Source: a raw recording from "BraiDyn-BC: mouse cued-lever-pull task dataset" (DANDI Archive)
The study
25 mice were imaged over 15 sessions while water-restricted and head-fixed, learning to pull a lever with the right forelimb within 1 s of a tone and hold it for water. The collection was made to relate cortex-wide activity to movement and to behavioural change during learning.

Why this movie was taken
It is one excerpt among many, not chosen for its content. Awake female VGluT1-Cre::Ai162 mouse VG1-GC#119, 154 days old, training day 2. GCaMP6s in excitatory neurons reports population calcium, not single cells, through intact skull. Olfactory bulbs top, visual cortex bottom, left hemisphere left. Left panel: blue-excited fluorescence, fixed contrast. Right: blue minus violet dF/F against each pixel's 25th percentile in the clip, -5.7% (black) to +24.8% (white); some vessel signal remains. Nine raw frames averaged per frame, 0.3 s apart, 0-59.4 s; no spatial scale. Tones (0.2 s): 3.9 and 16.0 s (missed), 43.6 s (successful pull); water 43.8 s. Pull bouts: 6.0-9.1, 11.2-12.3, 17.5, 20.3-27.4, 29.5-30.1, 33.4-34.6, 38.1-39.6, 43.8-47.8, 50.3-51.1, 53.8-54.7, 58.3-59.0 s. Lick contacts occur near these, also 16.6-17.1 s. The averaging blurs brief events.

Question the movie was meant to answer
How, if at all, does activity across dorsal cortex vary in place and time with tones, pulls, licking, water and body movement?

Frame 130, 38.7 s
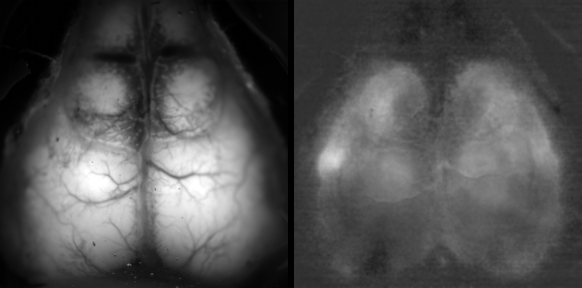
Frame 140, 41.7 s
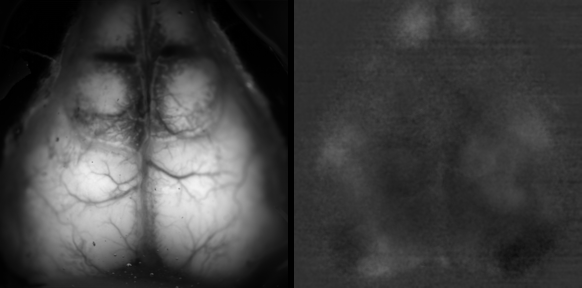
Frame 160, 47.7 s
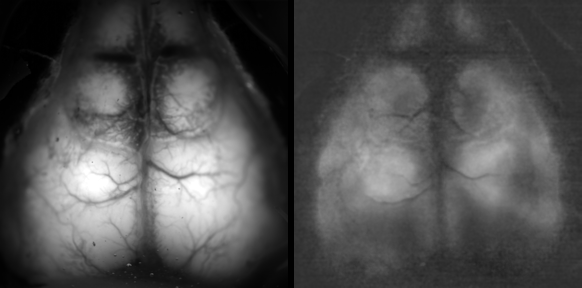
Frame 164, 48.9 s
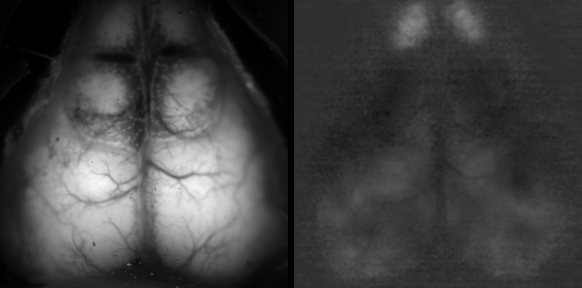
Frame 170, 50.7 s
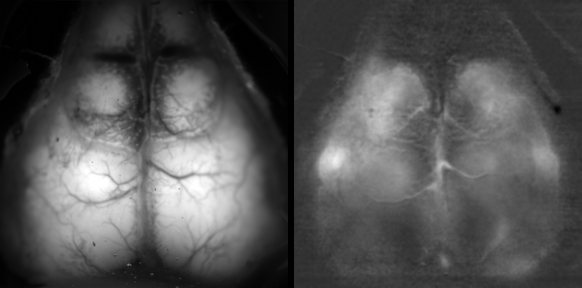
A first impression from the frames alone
The 'successful' cued pull may be a self-paced pull that happened to follow the tone. Before the 43.6 s tone, limb and visual cortex are already far below reference (42.3 s), and the bulbs sink to their minimum at 43.2-43.5 s. Low bulbs and quiet lateral or limb cortex also precede the uncued pulls at 38.1 s (see 37.2 s) and 58.3 s (see 57.6 s). The pull follows the tone by only about 0.2 s on training day 2. Uncued pulls start every 3.5-6.5 s in this half of the clip, so one was due near this time. Inference: the trial may be a chance hit that looks like a cued response. If so, early-session 'success' maps would mix cued and accidental pulls. This is one event, and 0.3 s averaging cannot resolve a fast reaction.

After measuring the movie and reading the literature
Was the rewarded pull merely well timed?
On training day 2 this mouse pulled the lever so regularly that a pull was due when the clip's only rewarded tone sounded, so that one "success" may be a coincidence, but the quiet brain state before the tone cannot show it, because a low signal also follows long pauses and also came before one clearly slower, response-like hit on day 15.

Whether tones on day 2 drew more pulls than chance cannot be tested here: that needs every tone and pull of the session, and full frame rate. This clip offers one rewarded tone.

What is seen: before the 43.6 s tone, limb and visual cortex and the bulbs are 4-5% below reference with a flat background. Frontal cortex is not depressed, and the bulbs' clip minimum comes earlier, before an uncued pull.

The state does not tell why the mouse pulled. Bulbs and limb were both in their lowest tenth before 1 of 3 short-latency hits (this one), 1 of 5 slower hits and 0 of 12 misses. Uncued pulls show signals falling as pauses lengthen; extrapolated to this 4.2 s pause they predict the bulb value well, while the limb value is barely inside the range. The extrapolation goes beyond the longest uncued pause, 3.6 s. So pause length is the likely cause for the bulbs and possibly not the whole cause for limb. Cortical onset and map match uncued pulls, as they would for a cued pull of the same kind.

Behaviour carries the case. The task delays a tone after early pulls. From the clip's gaps, the chance of a pull within 1 s is 0.54 (0.46-0.65); session success was 0.49. On day 15 success was 0.73 against a similar chance estimate of 0.54, but its upper bound, 0.68, is not excluded. Day-2 success is at or below chance in 2 of 3 sessions; in the third, mouse 51, the estimate fails and a model gives 0.03-0.36 against 0.15. The simulation overshoots this mouse's real rate.

Against coincidence: trained mice on a comparable task respond most often near 160 ms; no cortical rise precedes the tone; and the missed 16.0 s tone was followed by cortical activity, licks and a late pull.

Could processing have made it? Averaging nine frames hides any lead below about 0.3 s and could hide a pre-tone rise or a tone response. The percentile reference guarantees some 'below zero' values, and violet subtraction may deepen them. Taking one minute of a 30 min session makes the chance rates rough; the clip's late position may not represent the session.

I put coincidence at about 58% for this one trial. Pre-pull dips and the recent-pull confound are published (PMC9671502), as is cue-time cortical phase predicting pulls (PMC13738511, abstract only). The passages read in the source give no chance level. What remains is a caution to compare latencies with shuffled tones before averaging early hits.

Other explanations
(a) Real fast tone-evoked pull, about 35%. FOR: published 160 ms mode; no pre-tone rise; after the 16.0 s 'miss' lateral cortex rose from the 16.2 s bin, with licks at 16.6 s and a late pull at 17.5 s. AGAINST: 5 of 8 hits took 0.5-0.7 s; the missed tone at 3.9 s evoked +1.3% at most; day-2 success at the chance estimate. (b) The tone hastened a due pull, about 7%; inseparable at 0.3 s. (c) Trough as a signal special to self-paced pulls: not supported. Both-low state precedes 1 of 5 longer-latency hits and 1 of 3 short ones; but 0 of 12 misses, so a link between low state and responding is not excluded (too few, two mice dominate). (d) Processing artefact: broad bilateral parenchymal fall with a flat background argues against motion or display, but subtraction, residual vessel signal and the clip's downward visual drift may add to its depth.

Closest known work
Nearest opened in substance: PMC9671502 (passages): wide-field calcium before self-initiated lever pulls with a 3 s lockout; inhibition from about 5 s before, pulls at preferred slow phases, oscillations 'likely enforced by repetitive' recent pulls. Same: trough before self-paced pulls and the recent-pull confound. Differs: no tone, no bulbs. PMC13738511 and arXiv copy PMC13746218 (opened; abstract only available): phase of a resting rotational mode when a randomly timed cue arrives predicts whether the mouse pulls the lever. Same: state at cue and outcome. Differs: the abstract does not ask whether hits are coincidences; dataset unknown. PMC12370711 (passages): sound-cued bimanual lever pull, latency mode about 160 ms; trained mice, no brain state. PMC5088187 (passages): hits and false alarms with pupil change in go/no-go licking. What is left as new: only the question of coincidental hits in this dataset, created by its timer rule; unproven here.

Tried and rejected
Pre-tone trough as classifier of hits: fails (1/3 short, 1/5 longer, 0/12 misses). Cortical onset relative to lever and rise-map similarity: non-discriminating. Renewal simulation: chance hit fraction 0.65-0.98 for 119 d2, above the real 0.49, so it overshoots; 0.22-0.62 for 119 d15; it predicted too many tones for 54 d6 and 51 d2 and too few for 125 d2, and ignores the hold rule. Not relied on. Grid chance 0.97 after 3 s quiet rests on 1.9 s and was dropped. Day 15: 61/84 exceeds 0.54 (p 0.0006) but not the estimate's upper bound of 0.68 (p 0.41); excess over chance day 15 minus day 2 is 0.24 [0.04-0.44], with resampling of few gaps that understates uncertainty. 54 d6 success 0.62 exceeds its estimate 0.43 [0.34-0.51]. Pause-length correlation on day 2 without the cued point is a trend only by rank (bulbs p 0.07, limb p 0.09).

